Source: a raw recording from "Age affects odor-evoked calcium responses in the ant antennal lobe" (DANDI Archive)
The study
The authors ask whether odour coding in the antennal lobe differs between young, nurse-like clonal raider ants (Ooceraea biroi, about two weeks old) and older, forager-like ants (about two months old). Ants received five general odorants, two alarm pheromones or paraffin oil solvent, with odours at 3% or 48%.

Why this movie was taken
It is one recording of many in that collection, not chosen for what it shows. A 20-day-old worker (clonal line B; ie1-DsRed, ObirOrco-QF2, 15xQUAS-GCaMP6s) gets 48% 3-hexanone, a general odorant, triggered from 2.4 to 7.4 s. GCaMP6s reports calcium in Orco-positive olfactory sensory axons in the glomeruli. Right antennal lobe; up is lateral, right is anterior, though the picture may be rotated or mirrored. Top: mean of 4 planes 25-70 µm deep; bottom: 85-130 µm. Left: fluorescence, contrast set separately per row; right: dF/F against the first 3 volumes (dark grey none, brighter a rise, black a fall). There are 40 volumes, 1.21 s apart, 0-47.18 s; 0.385 µm per pixel. Only 8 of 33 planes are used, so some glomeruli are missed. Planes are aligned in x and y only: depth motion can cause flicker or mottling, and bleaching slow dimming.

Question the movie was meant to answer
Does calcium in the glomeruli change around the odour stimulus, and if so where, when and for how long?

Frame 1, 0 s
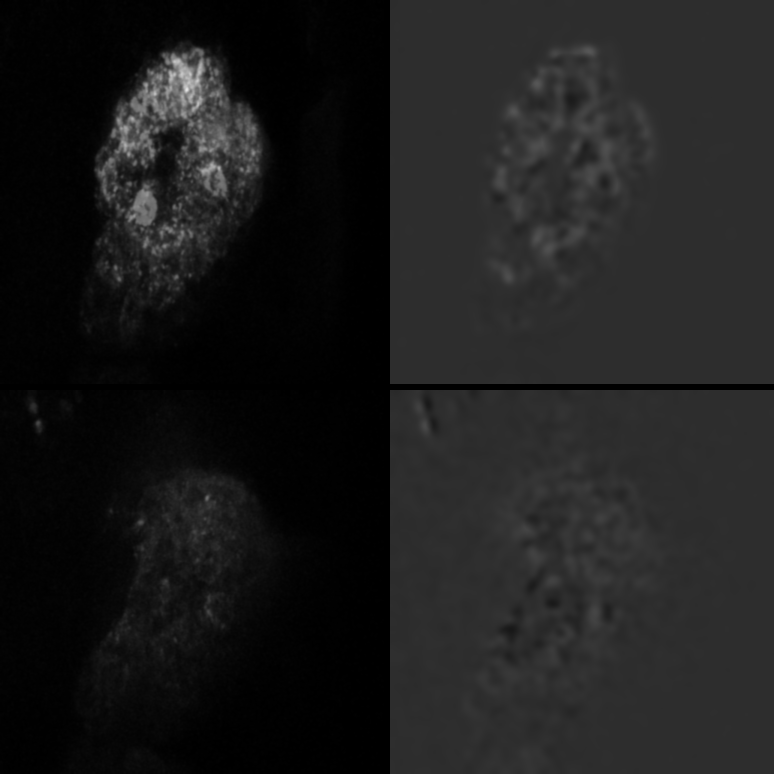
At rest, the antennal lobe holds the terminals of Orco-positive olfactory sensory neurons, whose cell bodies sit in the antenna. Each neuron's odorant receptor pairs with the co-receptor Orco to form a ligand-gated cation channel; odour binding depolarises the neuron, spikes travel down the antennal nerve, and calcium enters the terminals to drive transmitter release onto projection neurons and local interneurons. In ants, as in other insects, axons sharing a receptor generally converge on one glomerulus, so an odour's identity becomes a pattern of active glomeruli. The 3-hexanone pulse will test which terminals respond, and for how long. GCaMP6s follows calcium in these axons only, and its slow decay will outlast brief firing.

Before the odour, fine axonal puncta fill the superficial lobe around a darker core, probably neuropil or tracts with few labelled terminals. Two compact, brighter glomeruli flank the core; their brightness could mean dense axons, strong expression or higher resting calcium, and does not show a response. Deeper terminals look dimmer, perhaps partly from light scattering. The dF/F shows only fine mixed rises and falls, with no whole glomerulus lighting up, fitting noise or slight movement. This volume is part of its own baseline, so the lobe is best read as unstimulated.

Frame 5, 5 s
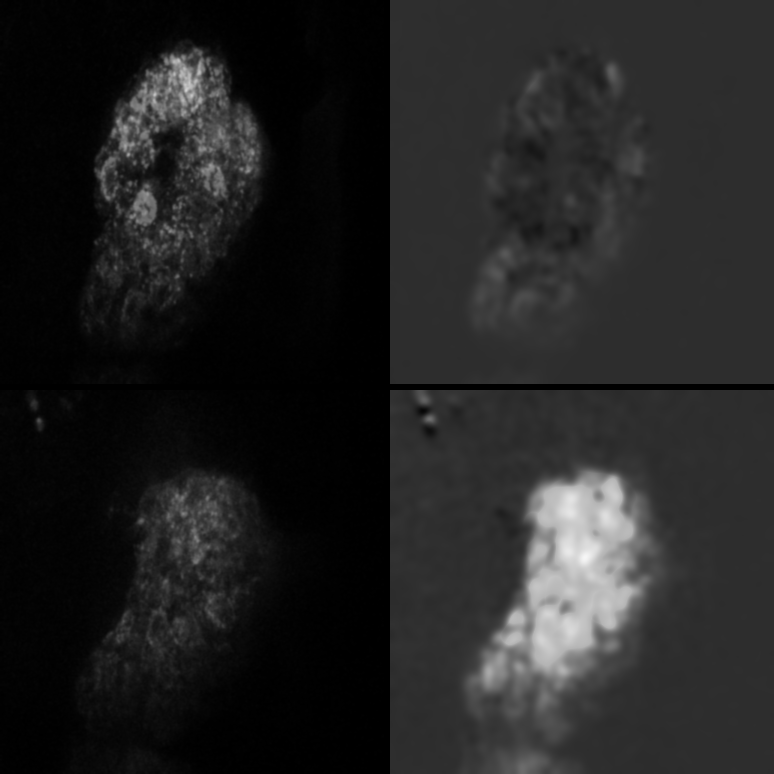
The deep antennal lobe has begun responding to 3-hexanone: many Orco-positive terminals brighten steeply, as expected if odour-opened receptor channels drive spikes that admit calcium into the axon endings. After the trigger, a few deep glomeruli rise faintly by about 3.6 s, one ring-shaped glomerulus most clearly (about 20%); by 4.8 s the rise covers most of the deep lobe in rounded, glomerulus-sized patches. The lag of one to two volumes probably reflects odour delivery plus GCaMP6s rise time.

Superficial terminals differ: the two compact glomeruli stay steady, most of the layer is flat or slightly lower, and only its medial end and anterior edge rise weakly. Resting brightness therefore does not predict responsiveness, and receptors tuned to this ketone may project mainly deeper, although isopropanol also drives mainly deep terminals in this same ant, so the bias may not be specific to 3-hexanone. Brighter tissue moving into the deep planes is an unlikely cause: deep raw fluorescence roughly doubles in one volume while the fine texture of the superficial lobe hardly changes. The dim deep baseline still inflates the percentage.

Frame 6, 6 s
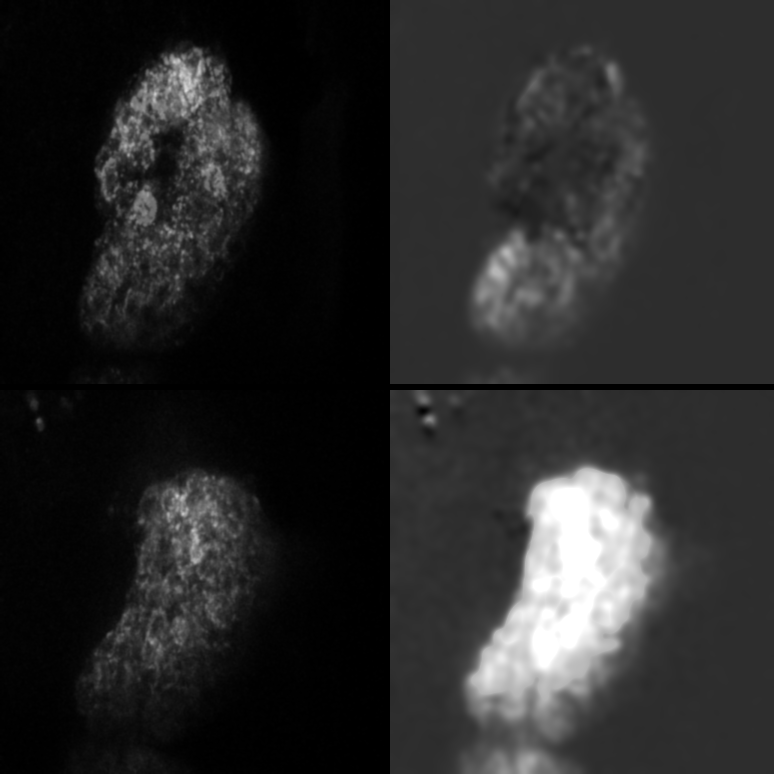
Calcium is still building in the sensory terminals while the odour valve is open, and more of the lobe is being drawn in. The deep lobe, patchy a volume ago, is now raised almost throughout: its medial-posterior arm and anterior margin have filled in, while the early central band remains strongest. Such a spread could mean that weakly sensitive receptors are recruited as 3-hexanone accumulates at the antenna, or only that weaker responses took longer to become detectable. At 48%, many receptor types may be driven beyond their best ligands. The strongest glomeruli reach display white, so they cannot be ranked.

The superficial medial end now clearly responds, with separate patches brightening in raw fluorescence too, and the anterior edge rises modestly. The two compact glomeruli and the core remain flat. Their steadiness argues against a large depth shift of the whole lobe, though local movement in the deep planes remains possible. A separate patch beyond the medial end also rises, possibly the opposite lobe's edge.

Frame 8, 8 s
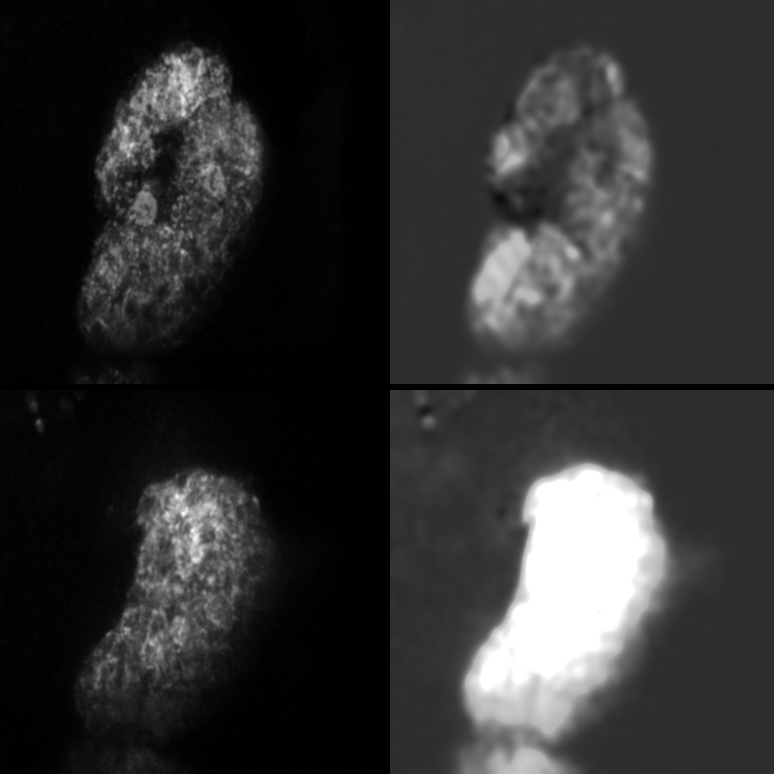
Calcium in the Orco-positive terminals is still climbing about a second after the odour command ended at 7.4 s. Odour probably lingers in the airstream and on the antenna, keeping receptor channels open, while GCaMP6s lags behind calcium; the volumes cannot separate these causes. The deep lobe was nearly all raised already, and now much of its anterior margin and medial arm reaches display white too. That hides further growth in dF/F, but deep raw fluorescence, already more than five times rest, still grows by about a third in one volume, so the deep terminals are far from a plateau.

The superficial layer is recruited later and more weakly. Its posterior-medial glomeruli strengthen into one continuous patch, the anterior rise spreads inward toward the core, and lateral glomeruli, faintly raised just before offset, become clearer. Weaker odour sensitivity could explain the delay. A posterior-edge patch brightens most abruptly, but its fine texture changes and tissue beside it darkens, so local movement may contribute. The posterior compact glomerulus still shows no rise, arguing against uniform activation of every terminal.

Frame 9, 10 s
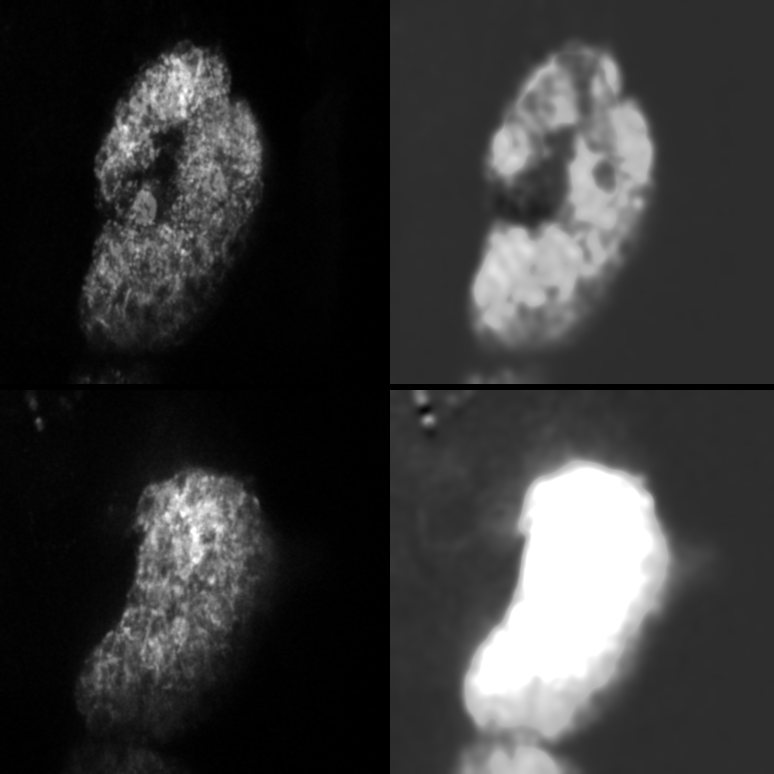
Sensory terminals in the superficial lobe now join the response strongly, more than two seconds after the odour command ended. GCaMP6s lag alone is unlikely to explain so late and steep a rise, so 3-hexanone probably still reaches the antenna, and less sensitive receptors may only now be driven hard. The anterior side, mottled a volume ago, fills into broad raised patches; the posterior-medial patch spreads toward the core, and lateral glomeruli strengthen modestly in dF/F.

The anterior compact glomerulus stands out as a sharply bounded island, up only about 30% while tissue beside it nearly doubles. It began about three times brighter, however, and the absolute gain in fluorescence is similar, so the island may reflect its bright baseline rather than an insensitive receptor; with four planes averaged, the gain may also belong to tissue above or below it. The posterior compact glomerulus gains no fluorescence at all, which makes it the better candidate for a non-responder and argues against a general brightness change. The posterior-edge patch persists as a rounder, glomerulus-like unit, making a true response likelier. Deep raw fluorescence is still rising, to about seven times rest.

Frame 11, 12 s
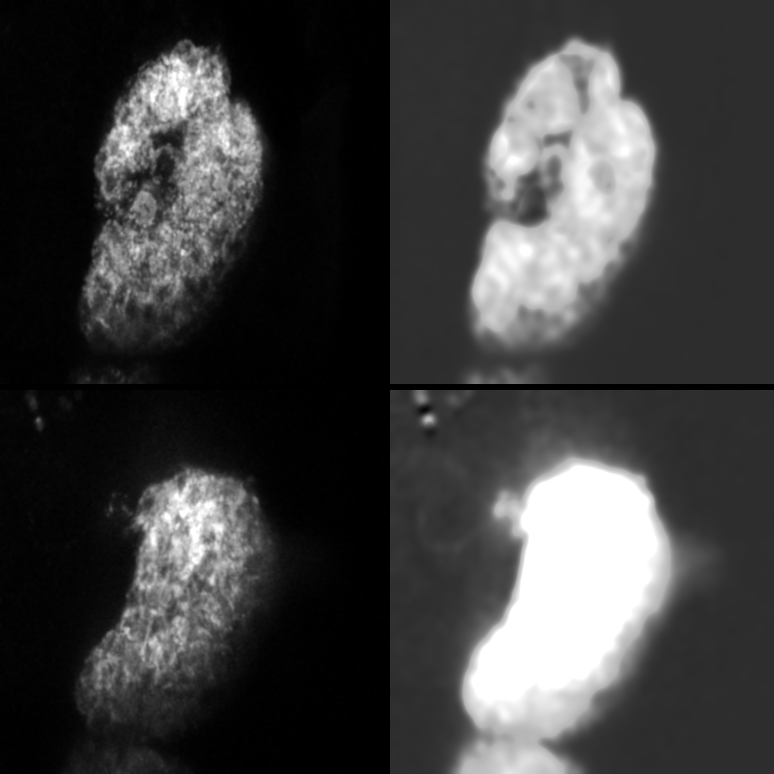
Terminal calcium is still rising more than four seconds after the odour command ended, now across most of the superficial lobe. The anterior and lateral mottling fills in fastest by 11 s; over the next volume the rise mainly strengthens, to about 2.5 times resting raw fluorescence. The deep lobe, at display white in dF/F, still gains raw fluorescence but more slowly, near nine times rest. Lingering 3-hexanone probably keeps driving the axons, although calcium accumulation or slow recovery could contribute.

The anterior compact glomerulus is up about 75%, less than its neighbours in proportion but similar in absolute gain, so its terminals may well respond, unless the light comes from tissue above or below. The posterior one rises by less than 10% in raw fluorescence while nearby glomeruli at least double, and remains the clearer non-responder. A looped structure emerges in the core, and puncta appear abruptly beside the deep lobe's posterior-lateral edge. Both were nearly dark before, so they may be newly active terminals or tissue moving into the planes. For the puncta, activity is somewhat likelier, since a similar cluster brightens in another ant given this odour.

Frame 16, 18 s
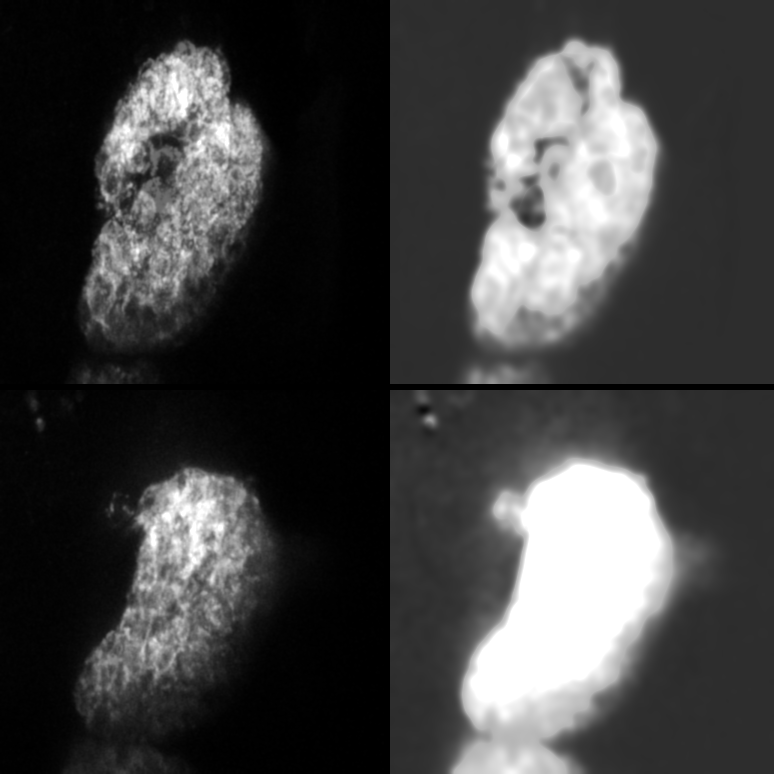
The Orco-positive terminals in both layers reach a broad calcium peak together at about 16-17 s, some nine seconds after the odour command ended, and nearly hold it at 18 s. The superficial response gains little after about 13 s, at nearly three times resting raw fluorescence; the deep lobe, at display white in dF/F, levels off in raw fluorescence at more than nine times rest. GCaMP6s typically decays over a second or a few, so slow indicator kinetics alone are unlikely to explain this; lingering 3-hexanone, prolonged receptor activation or slow calcium clearance probably contributes. In Drosophila, after pulses shown to end sharply, calcium in most Orco-axon glomeruli falls rapidly and reaches baseline within 20 s (PMC5960692), though at far greater dilution.

Differences between glomeruli persist. The anterior compact glomerulus doubles, still an island in dF/F, while the posterior one gains at most about a quarter as nearby tissue rises several-fold.

The core fills gradually until about 17 s, while the posterior compact glomerulus slowly changes its inner texture. At 18 s the texture of both layers changes abruptly and ring-like outlines sharpen, pointing to a depth shift. Newly active axons and displaced tissue cannot be separated in the core.

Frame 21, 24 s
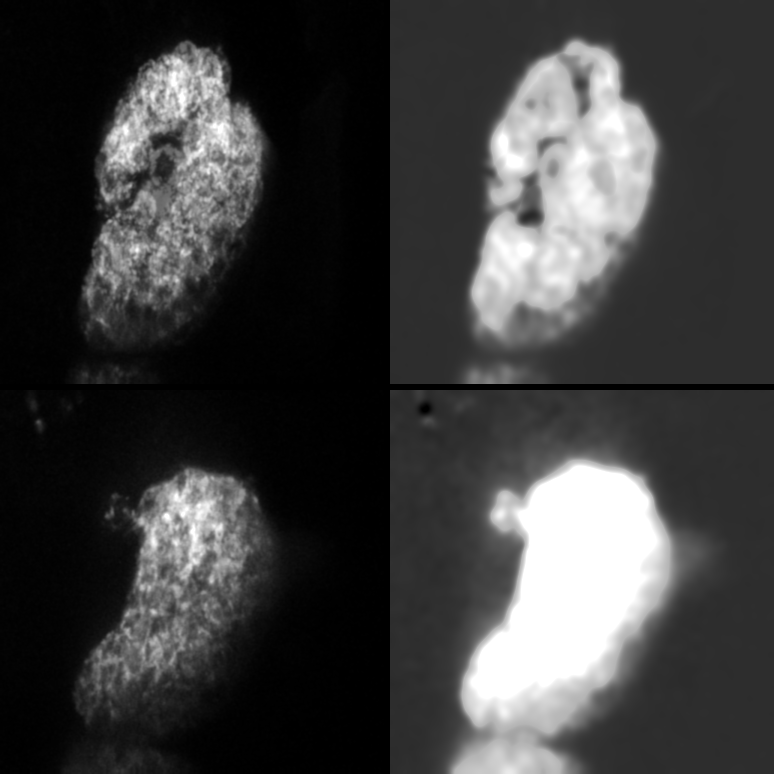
Terminal calcium has started to fall across the whole lobe, though most of it persists about 17 seconds after the odour command ended. Raw fluorescence declines in both layers from about 19-20 s, and by 24 s each has lost nearly a fifth of its peak rise; the deep lobe's loss is hidden in dF/F, where it stays at display white. So long a tail keeps lingering 3-hexanone, prolonged receptor activation or slow calcium clearance likelier than indicator lag alone.

The fall is uneven. The rise thins fastest at the medial end and along the anteromedial margin, leaving dim, mottled tissue around brighter glomeruli; the anterior and lateral glomeruli have also lost about a fifth or more, while the posterior-medial ones have lost only about a tenth. Terminals may be recovering as odour falls below their receptors' thresholds, at different times in different receptor channels.

The anterior compact glomerulus remains an island in dF/F. The mottling in the core resolves by 19 s, when a hook-shaped posterior patch sharpens beside it, and both then stay nearly fixed as the fine texture drifts back toward its state before 18 s. That fits the depth shift settling, not newly recruited axons.

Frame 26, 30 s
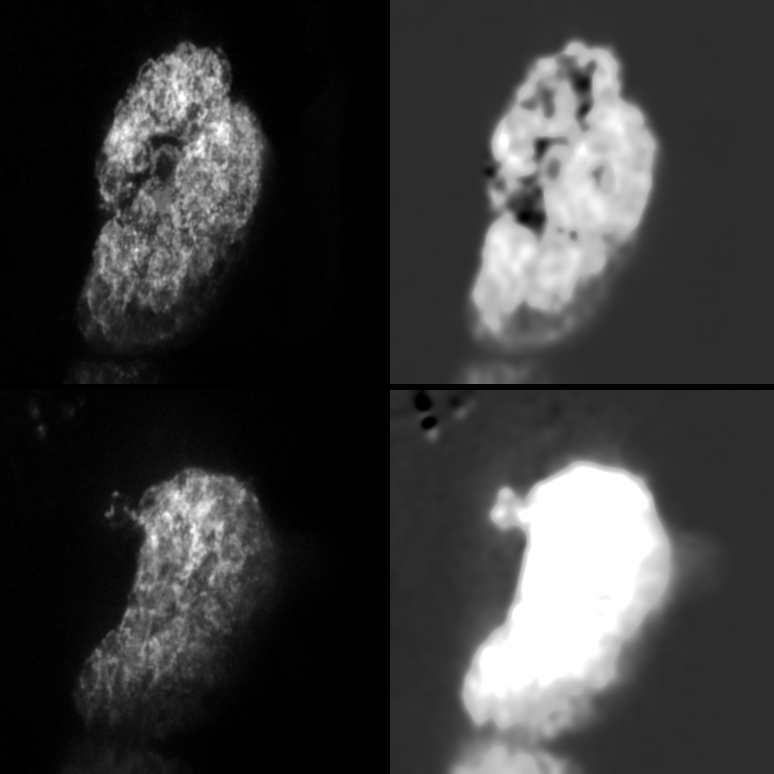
The sensory terminals of both layers are recovering at the same slow pace: by 30 s, about 23 seconds after the odour command ended, raw fluorescence shows that each has lost about a third of its peak rise. The lateral glomeruli have lost about 40%, the anteromedial margin and medial end still more, while the posterior-medial and central anterior glomeruli keep most of theirs. The medial end responded early and the lateral glomeruli late, so order of recruitment does not predict recovery; receptor deactivation or calcium clearance may differ between channels.

Grey gaps open between the lateral glomeruli from about 28 s and widen by 30 s. Their underlying decline is smooth, but the fine texture of both layers also jumps at 28 s toward the pattern seen at 18 s, with ring-like outlines re-emerging, so a second depth shift shapes the gaps. It may also explain why the area around the posterior compact glomerulus drops below baseline; this need not be inhibition.

In the deep lobe the anteromedial border greys slightly, and a small spot falls below display white by 30 s. It lies in the ring-shaped glomerulus that rose first at 3.6 s, so an early responder is also recovering early.

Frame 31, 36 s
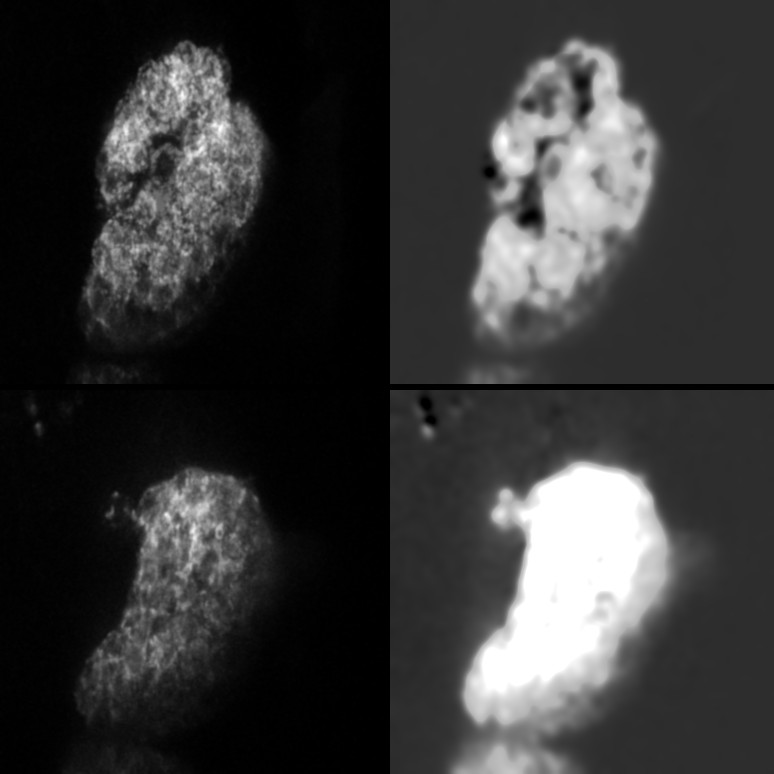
The Orco-positive terminals keep recovering slowly, and glomerulus by glomerulus, almost 29 seconds after the odour command ended; by 36 s both layers have lost about half of their peak rise in raw fluorescence. In the superficial lobe, small low spots open along the anterior edge from about 33-34 s and deepen by 36 s, the medial field splits into separate rounded patches, and the lateral gaps widen. The fine texture shifts back at 32-33 s, undoing much of the depth change seen at 28 s, yet the gaps keep widening, so most of this is falling calcium.

The anterior glomeruli lose roughly 40% of their remaining rise in this interval, the posterior-medial ones about a fifth and the central anterior ones about an eighth. Anterior and central glomeruli both joined late, so calcium probably clears at rates set by each receptor channel rather than by order of recruitment, as 3-hexanone or receptor activation fades.

In the deep lobe, the small internal spot grows into a notch within the first-responding ring-shaped glomerulus, and the anteromedial border greys further, while much of the central band stays at display white. The fall in raw fluorescence supports a calcium decline there.

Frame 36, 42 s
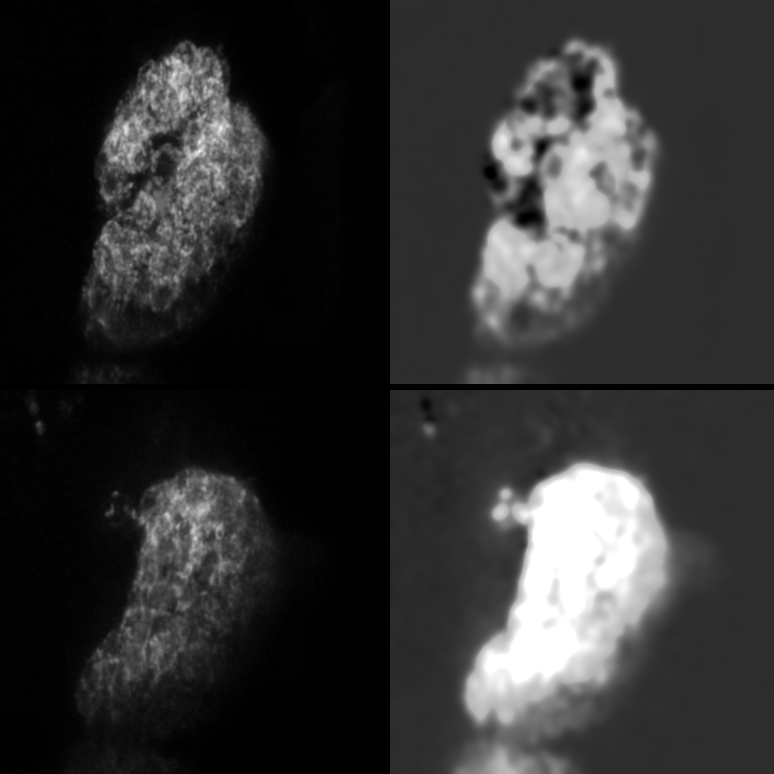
The deep terminals continue to lose calcium about 35 seconds after the odour command ended, and the loss now shows in dF/F as well. Grey spots multiply inside the deep lobe from about 38 s, and by 42 s they join into seams through its anterior half and into the early-responding central band, leaving separate bright patches. Raw fluorescence has fallen in step with the superficial layer, each keeping about 40% of its peak rise, so deep recovery is not later; it only now drops below display white. The patchiness suggests that receptor channels differ in peak response or clearance rate, and the ring-shaped glomerulus that responded first is among those closest to baseline.

In the superficial lobe, the anterior edge breaks up further and the lateral gaps deepen, while the posterior-medial and central anterior glomeruli lose less and stand out as rounded units, one medial glomerulus starting to split by 42 s. Their receptors may still be binding residual 3-hexanone, or their terminals may clear calcium slowly. Tissue around the posterior compact glomerulus and at the posterior edge falls further below baseline; slow depth drift or bleaching could explain that without inhibition, as the posterior edge also darkens in another recording of this ant.

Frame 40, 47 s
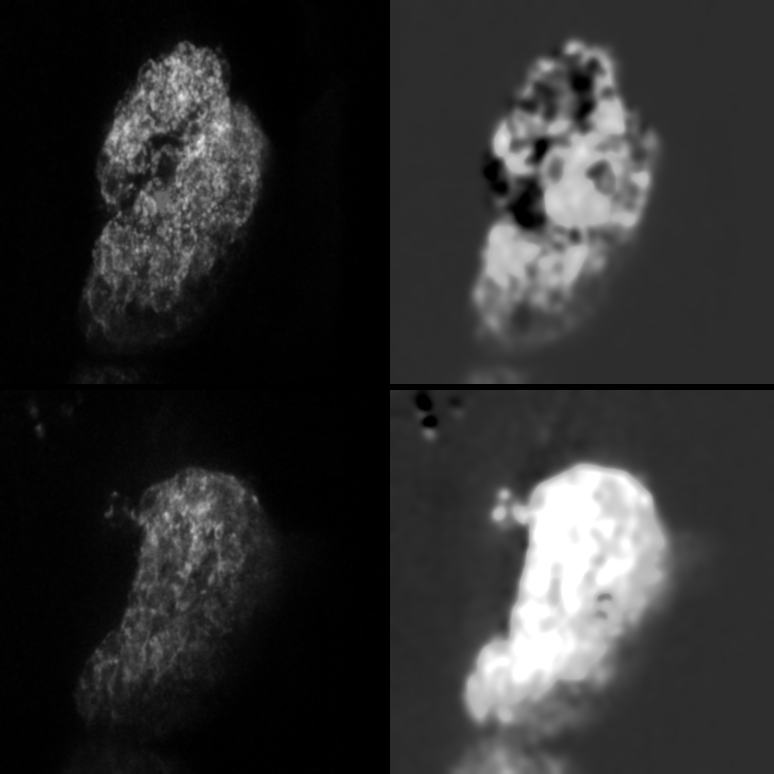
The terminals are still clearing calcium unevenly, and the recording ends almost 40 seconds after the odour command with the response incomplete: each layer keeps about 30% of its peak rise in raw fluorescence. Posterior-medial glomeruli retain nearly half of theirs, lateral ones only about an eighth. In the superficial medial field, one rounded glomerulus, already slit, opens into a ring by 44-45 s and fragments by 47 s, losing calcium faster than its posterior neighbour. Its interior may clear faster than its rim, but the fine texture is again drifting toward its state at 28-30 s, so depth change probably helps to hollow it. The central anterior glomeruli persist, while the lateral gaps and the anterior edge fade further.

In the deep lobe, the seams widen in the anterior half, yet much of the posterior and central parts stays at display white. Two small dark arcs sharpen by 47 s within the ring-shaped glomerulus that rose first at 3.6 s; it keeps only about 15% of its rise, half the average for the layer, so early, sensitive terminals need not stay active longest. Overall, 3-hexanone evoked a broad, long-lasting response whose onset, strength and recovery differ between glomeruli; lingering odour and slow clearance remain inseparable here.

